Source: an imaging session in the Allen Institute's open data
# The longer a picture stands still, the more active most inhibitory cells in visual cortex become

Neurons are usually expected to answer a new image and then tire of it. Most inhibitory neurons in this mouse's primary visual cortex did nearly the opposite. When a striped pattern changed, they gave a short burst and dropped to a low point two seconds later. They then climbed for twenty seconds or more while nothing on the screen moved, until the next change knocked them down again. A minority, concentrated near the brain's surface, ran the other way and faded as the picture aged.

The hour also contained a natural experiment. The mouse began by ignoring most changes, improved until it reported 43 in a row, and then abruptly quit. The inhibitory cells announced the changes throughout. That announcement tended to be stronger when the animal ran fast, with no sign that it depended on how well the animal was doing.

## The circuit and the task

Inhibitory neurons release GABA and control when their excitatory neighbours can fire. Other work divides them into a few families. Parvalbumin (PV) cells act quickly near the cell body. Somatostatin (SST) cells inhibit dendrites and other inhibitory cells. Vasoactive intestinal peptide (VIP) cells mainly inhibit SST cells. In layer 1, the outermost layer, further types deliver prolonged inhibition to the tips of dendrites.

In this young adult female, the calcium indicator jGCaMP8s was targeted to all of these families at once, so any family name given to a cell below is a guess. The recording followed 493 cell bodies in a column 400 µm wide, at eight depths from 42 to 320 µm, about 9.5 times a second. That spans layer 1 and layers 2/3, perhaps reaching layer 4. Activity is fluorescence above a cell's baseline (ΔF/F), and one "point" means one percent of that baseline. Some differences are given in standard deviations (SD) of a cell's own activity.

The mouse was at an early stage of training on a change-detection task, head-fixed on a running wheel. A stationary grating stayed on the screen and now and then turned by 90°, with no blank in between. A lick within a second earned water. A premature lick postponed the next turn, so nearly all long waits contained licking. There were 264 turns, typically 10 seconds apart and at most 55. There were also 34 sham turns in which nothing changed, and the mouse responded to only two of them. Cells began responding within one imaging frame of real turns, and no cell responded reliably to the shams.

## Three cells in four climb, and one in ten fades

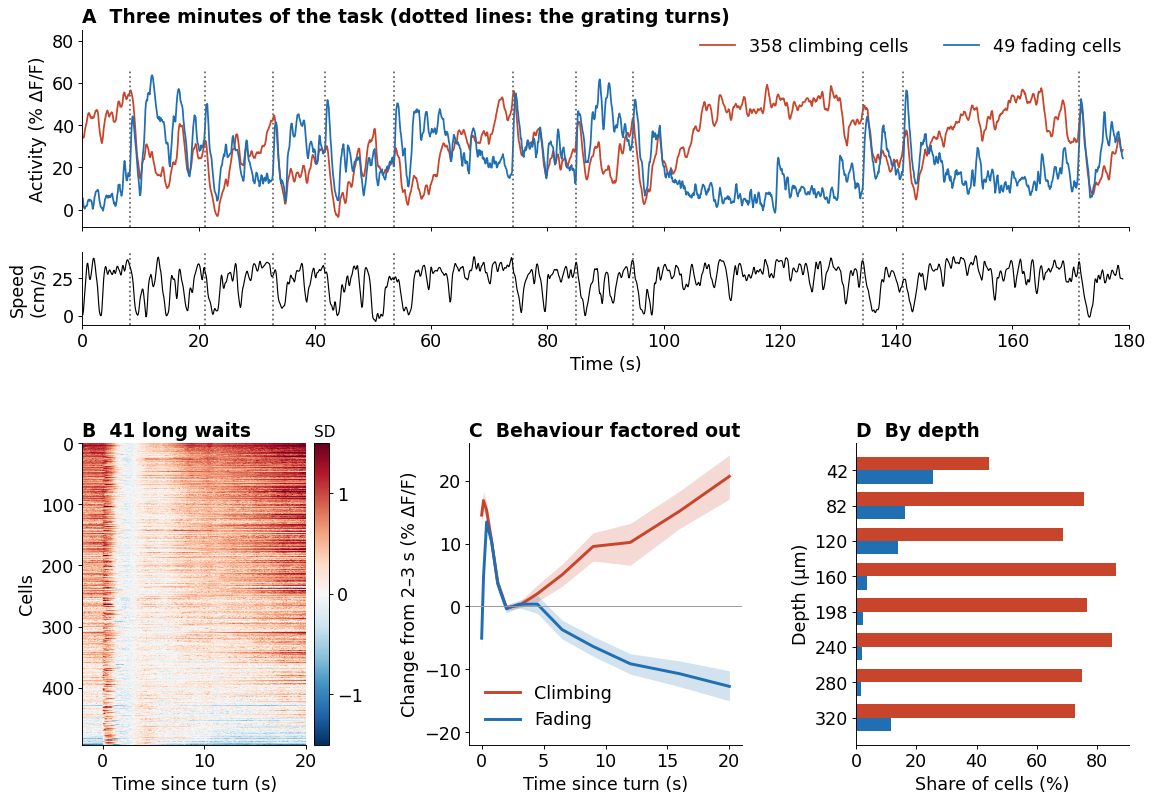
*A, the two groups during good performance. B, all cells during waits longer than 20 seconds, relative to 2–4 seconds after the turn and ordered by their behaviour in other waits. C, the time course after allowing for running, licking, reward and drift. D, the share of climbing (red) and fading (blue) cells at each depth.*

Between 2–3 seconds and 16–20 seconds after a turn, 358 cells (73%) became reliably more active, by 18 points on average. Another 49 (10%) became less active, by 12 points. These figures allow for running, licking, reward and slow drift. Each cell kept its tendency across separate halves of the trials (correlation 0.94). The age of the picture by itself explained about 10% of the variation in the population's mean activity, compared with 19% for running and 2% for licking and reward.

The climb was more than recovery from stopping to drink. In 40 long waits after unrewarded turns, the population rose in 32, by 8 points on average, while running speed stayed at 19–20 cm/s. The neuropil, the mesh of labelled fibres around each cell, also climbed, but climbing cell bodies brightened 2.4 times as much. Of the 49 fading cells, 41 dimmed even with that background left in, though typically by only 2–3%.

Two results call for caution. In 22 waits free of any licking, which could be followed for only nine seconds, the rise was an inconclusive 3 ± 3 points. And in the well-rewarded middle of the session, where picture age and time since water nearly coincide, only 4 points could be assigned to picture age.

Could the cells be anticipating water? That fits poorly. The population climbed by 14 points while the mouse was still missing most turns and by 16 after it had quit. In 258 of the 358 climbing cells, the size of the rise also depended on which grating was showing, which a general rise in expectation or arousal would not explain alone.

Slow adaptation is the likelier mechanism. With drifting gratings, PV and VIP cells grow more responsive over seconds while most SST cells grow less so (Heintz and colleagues, 2022). If a tiring source of inhibition gradually releases other inhibitory cells, they will climb. VIP cells also ramp up between familiar flashed images in a later stage of this task (Garrett and colleagues, 2020). Here, ramping needed no rhythm of flashes and involved too large a share of cells to be plausibly VIP cells alone.

## A new picture resets the climb

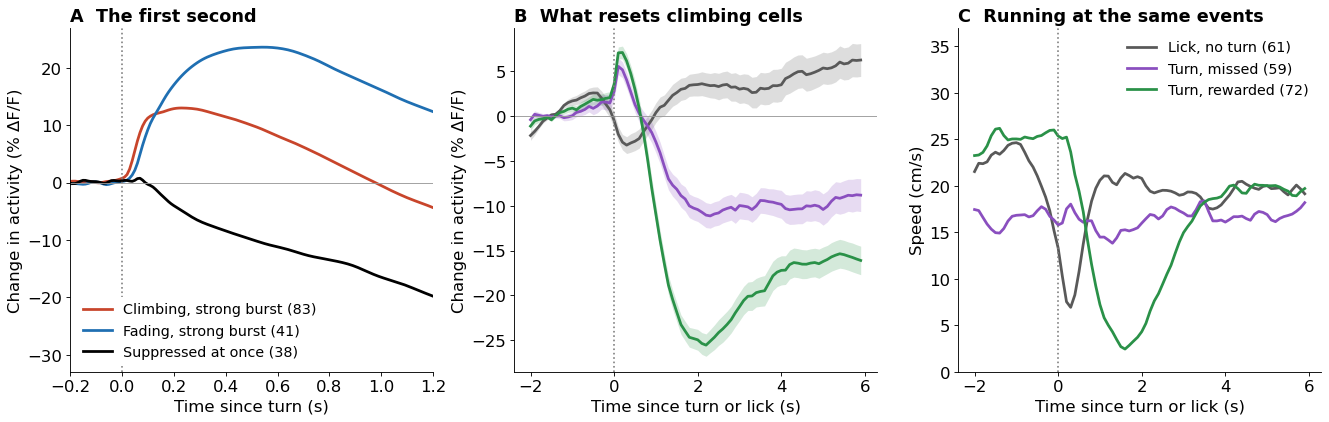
*A, responses to a turn in three sets of cells. B and C, the climbing cells and the running speed around turns and around licks made without a turn, before the mouse quit. Numbers in brackets count cells in A and events in C.*

In the first third of a second after a turn, 357 cells (72%) were excited, and the population rose by 6 points. The larger effect came afterwards. From 1.5 to 3 seconds, 414 cells (84%) sat below their earlier level, and the population was down 12 points. For most of these cells, the lasting effect of a new image was less activity.

Behaviour deepened this trough but did not create it. The population fell 20 points when the mouse stopped to drink. It still fell 7 points on 47 ignored turns during steady running, and 8 points on 11 turns during which the mouse stood still.

A brief pause to lick did not reset the cells. When the mouse braked and licked at an unchanged screen, the climbing cells dipped for about a second and carried on upward. Four to six seconds later they stood 5 points higher than before. At the same delay after a missed turn they stood 10 points lower, and after a rewarded turn 16 points lower.

The probable reason is that a turned grating drives a fresh, unadapted set of inputs, which restores whatever inhibition had worn off. Because cortical inhibitory cells depend heavily on local excitation, a withdrawal of that excitation could produce the same trough. Excitatory cells were not recorded, so both routes remain open.

## The fading cells respond later and lie mostly near the surface

The cells answered a turn in a repeatable order. Among those with a strong burst, 83 climbing cells reached half their peak in a median of about 70 ms and peaked near 0.2 seconds. The 41 strongly bursting fading cells took about 150 ms and peaked near 0.5 seconds. Timing this fine emerges only across many turns, and the differences are more trustworthy than the absolute values. No orderly wave rose from the deepest cells: the response was quickest at 160–240 µm (60–70 ms) and slower at 280–320 µm (about 100 ms), and fading cells accounted for much of the delay near the surface.

A cell's first moments foretold its next twenty seconds. The larger its burst, the less it climbed (rank correlation −0.59). Of the 49 fading cells, 48 burst. A separate 38 cells were suppressed from the outset, and 37 of those were climbers.

Fading cells made up 25% of the cells at 42 µm and 18% across the top three depths. They were only 2% of those between 160 and 280 µm, and reappeared at 320 µm (11%).

My guess is that the early bursters include PV cells and the immediately suppressed climbers include VIP cells, which strong gratings are known to suppress (Millman and colleagues, 2020). The shallow fading cells could be layer 1 types, which provide prolonged inhibition elsewhere in cortex (Abs and colleagues, 2018). The deep ones could be SST cells.

It is tempting to conclude that the fading cells hold the climbers down and slowly let go. This session neither shows nor excludes that. With picture and behaviour accounted for, the two groups fluctuated weakly together (correlation +0.2 to +0.3), but shared neuropil light could produce that much. The groups are best seen as the two ends of a continuum.

## The cells tell apart gratings of the same orientation

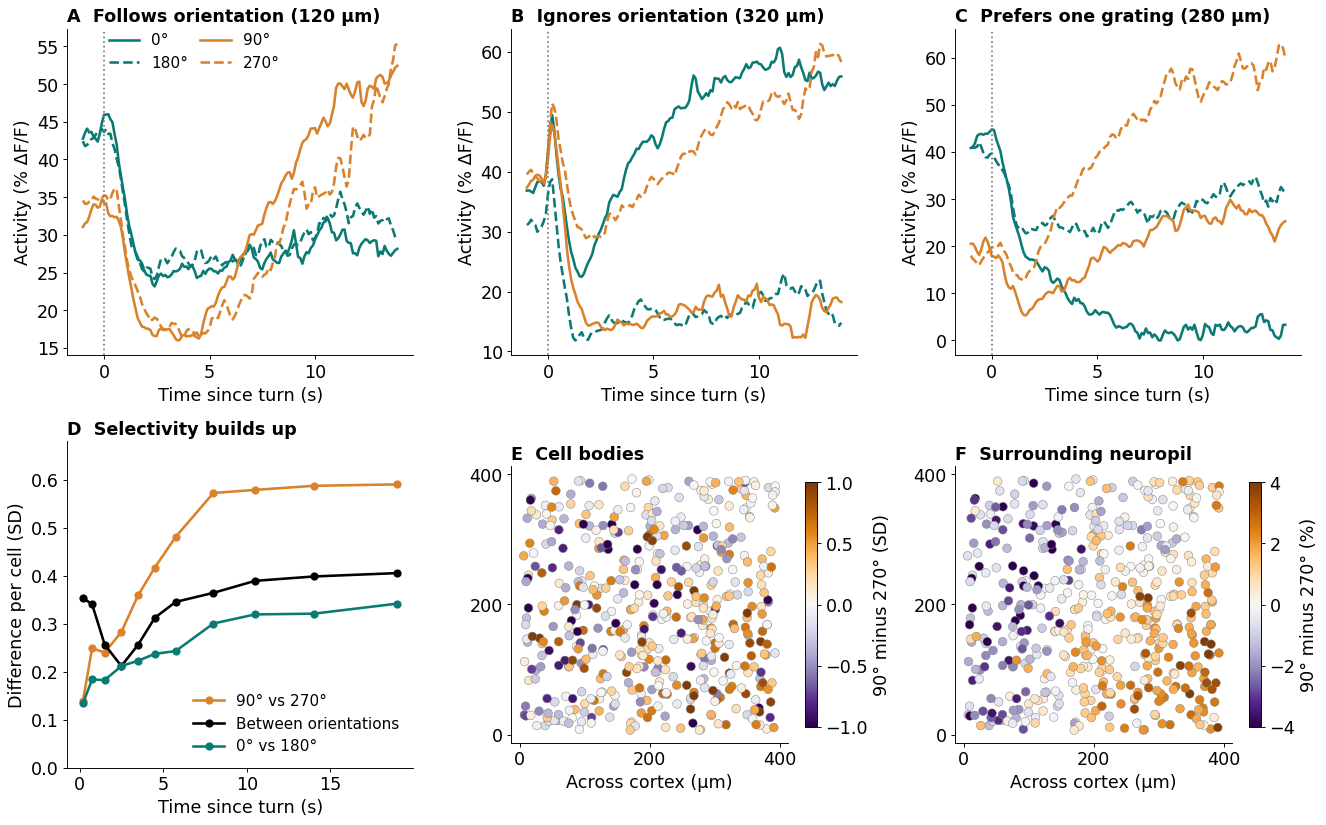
*A–C, three cells chosen to show different preferences. Lines of one colour share an orientation. D, the difference between gratings (root mean square across cells) as the picture ages; the earliest orientation values include carry-over from the previous grating. E and F, preference for 90° or 270° seen from above, with all depths overlaid.*

The grating took four angles: 0°, 90°, 180° and 270°. A stationary grating turned through 180° keeps its orientation, so a cell that cared only about orientation would see just two pictures. These cells saw four.

From four seconds after a turn onward, 73% of cells distinguished the two orientations. But 71% also distinguished 90° from 270°, and 48% distinguished 0° from 180°. In all, 84% separated at least one pair of equal orientation. Some cells disregarded orientation almost entirely, climbing for 0° and 270° while staying low for the other two.

This selectivity grew as the picture aged. Across cells, the difference between 90° and 270° was 0.14 SD during the burst and 0.57 SD at eight seconds (0.3 in the median cell), where it levelled off. The population identified which of the four gratings was showing on 92% of held-out trials within the first second, and on 95% at both six and twenty seconds. Inhibitory cells are often described as broadly tuned, yet together these held a reliable record of a motionless image.

The likely cue is where the light and dark bars fall, since a half-turn can exchange them. The exact images were not available to confirm this, but the layout of preferences supports it. Among cells that separated 90° from 270°, the share favouring 90° rose from 41% on one side of the field to 75% on the other. The gradient was loose among cell bodies (correlation with position 0.24) and clear in the neuropil (0.73). Cell bodies showed no such gradient for 0° against 180°.

Neighbouring points in visual cortex view neighbouring points on the screen, so a fixed bar should leave this kind of imprint. Mouse visual cortex also has patches that favour light or dark (Tring and colleagues, 2022), which inhibitory cells could inherit by pooling local input.

## Performance rose and collapsed while the change signal stayed

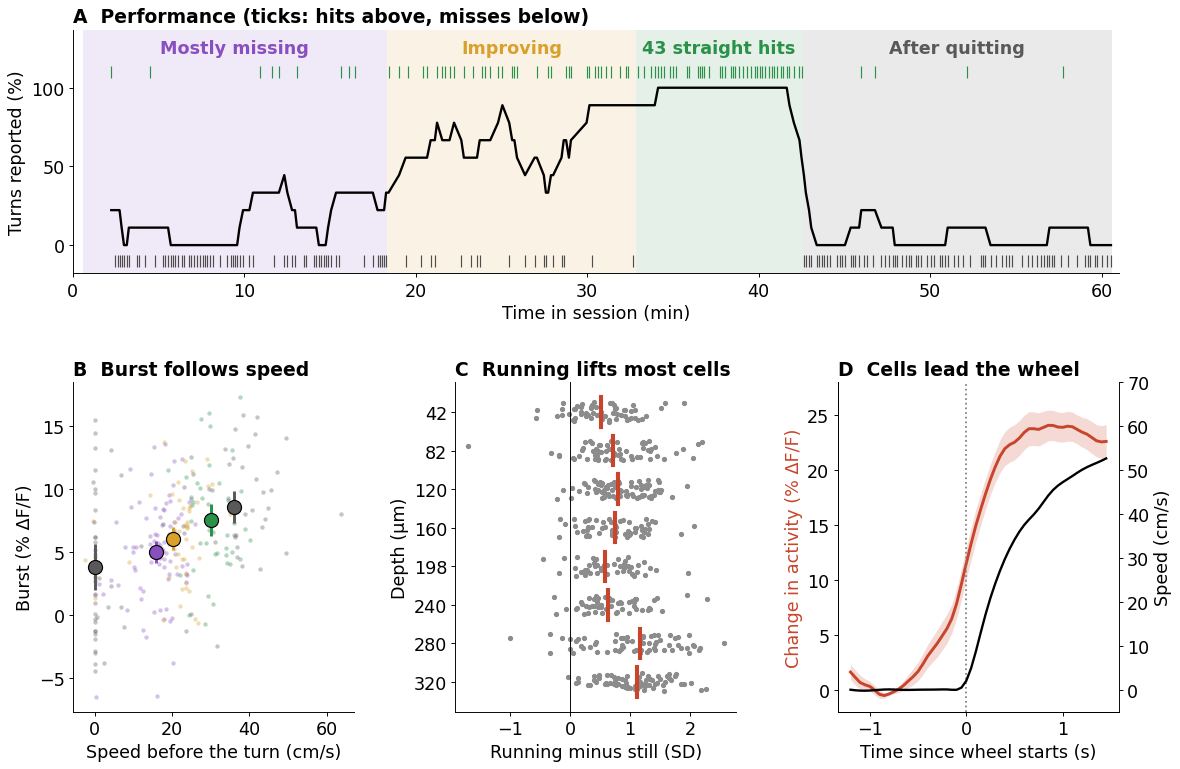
*A, the share of turns reported. B, the population burst on each turn, coloured by the periods in A. Large dots are means, with the last period split into standing and running. C, the effect of running on each cell, with medians in red. D, mean activity at 31 starts from rest.*

Leaving aside 15 turns with free water, the mouse reported 9 of 73 turns in the first 18 minutes and 36 of the next 54. It then reported 43 in succession, typically licking after 0.65 seconds. At 42.5 minutes, having received 0.93 ml, it stopped, and reported only 4 of the remaining 79. Most later licks registered at a sprint and may have been accidental contacts. One session cannot show whether the improvement was new learning or a return to a rule already known.

The burst grew by half as performance improved, from 5.0 to 7.6 points. That looks like a signature of learning, but running speed had also risen, from 16 to 30 cm/s. The period after quitting separates speed from performance. When the mouse was running, now at 36 cm/s, the burst was 8.6 points, at least as large as during the perfect streak. When it stood still, the burst was 3.8, or about 5 allowing for activity still sinking after the stop. With speed allowed for, the periods no longer differed reliably. Speed explained only a sixth of the variation between turns, however, and because it rose through the hour, elapsed time may share the credit.

The same cells carried the signal throughout: the pattern of responses across cells correlated at 0.86 to 0.90 between periods. The pattern from the first 18 minutes was enough to detect all 43 turns of the streak and 74 of the 75 turns missed after quitting, while flagging only 2 of the 34 shams. In a stretch of 43 hits mixed with 42 misses, no cell reliably distinguished the outcomes before the turn or during the burst. By one to two seconds, when the mouse was drinking, 338 cells did.

The evidence of a change was therefore present in this circuit whether or not the animal used it. The decision probably lay downstream, although excitatory cells, or effects too small for this many trials, could tell a different story.

The moment of quitting was itself odd. In the seconds after the last hit of the streak, the wheel rocked backwards and the population surged. It was already unusually active before the first missed turn, and at that turn it reached its highest level of the hour. Afterwards the mouse alternated sprints with complete stops. A startle or some discomfort may have ended its work as much as satiety did, but a single event cannot settle that.

## Running lifts nearly every cell and strengthens the picture

Those late sprints and stops exposed the effect of movement. Running raised activity in 427 cells (87%) and lowered it in only 7. The population averaged 5% above baseline at rest and 31% while running. The median effect was 0.5–0.8 SD from 42 to 240 µm and stepped up to 1.1 SD at 280–320 µm. Climbing and fading cells were lifted in similar proportions, 89% and 84%, so running and picture age act as distinct influences.

Running also strengthened the cells' preferences. During late running, the differences between gratings kept 81–93% of the strength they had earlier in the session. At rest they kept roughly 40–80%, depending on the pair, although that estimate draws on only about 100 seconds of stillness.

A well-known account holds that running excites VIP cells, which silence SST cells. That predicts a sizeable suppressed group, and almost none appeared. The result agrees better with the finding that PV, SST and VIP cells all increase their activity with running when a visual stimulus is present (Pakan and colleagues, 2016). Stronger visual drive together with arousal-related modulators such as acetylcholine is the probable cause.

## The cells anticipate a run, but rarely signal a false turn before a mistaken lick

The population began to rise about half a second before the wheel moved. In the last 0.3 to 0.1 seconds before a start, 167 cells (34%) were already more active and none was reliably less so. The population rose beforehand in 25 of 31 starts. Feedback from running itself cannot explain that lead. An arousal or motor-preparation signal could, as could a shift of posture too small to turn the wheel.

If the mouse licked early because its cortex had produced a false change signal, the burst pattern should have preceded those licks. A faint likeness appeared in the second before 24% of 132 premature bouts and 15% of random moments, a small and borderline excess. Only 6% of the bouts followed a pattern as strong as that before nine in ten correct licks. Most premature licks were probably guesses that arose elsewhere.

## What this suggests

In this one mouse, inhibitory cells in visual cortex reflected three things at once: which picture was present, how long it had been there, and whether the animal was moving. Because pupil and eye position were not available, arousal and gaze may contribute more than running speed reveals.

As for function, I can only guess. Inhibition that builds during an unchanging scene, and that is specific to that scene, could quieten the excitatory cells representing old information. Its collapse after a change would then give the new image a few seconds of freer passage. If so, excitatory cells in the same column should fade as their inhibitory neighbours climb, and briefly silencing the climbing cells should bring the old picture's response back.

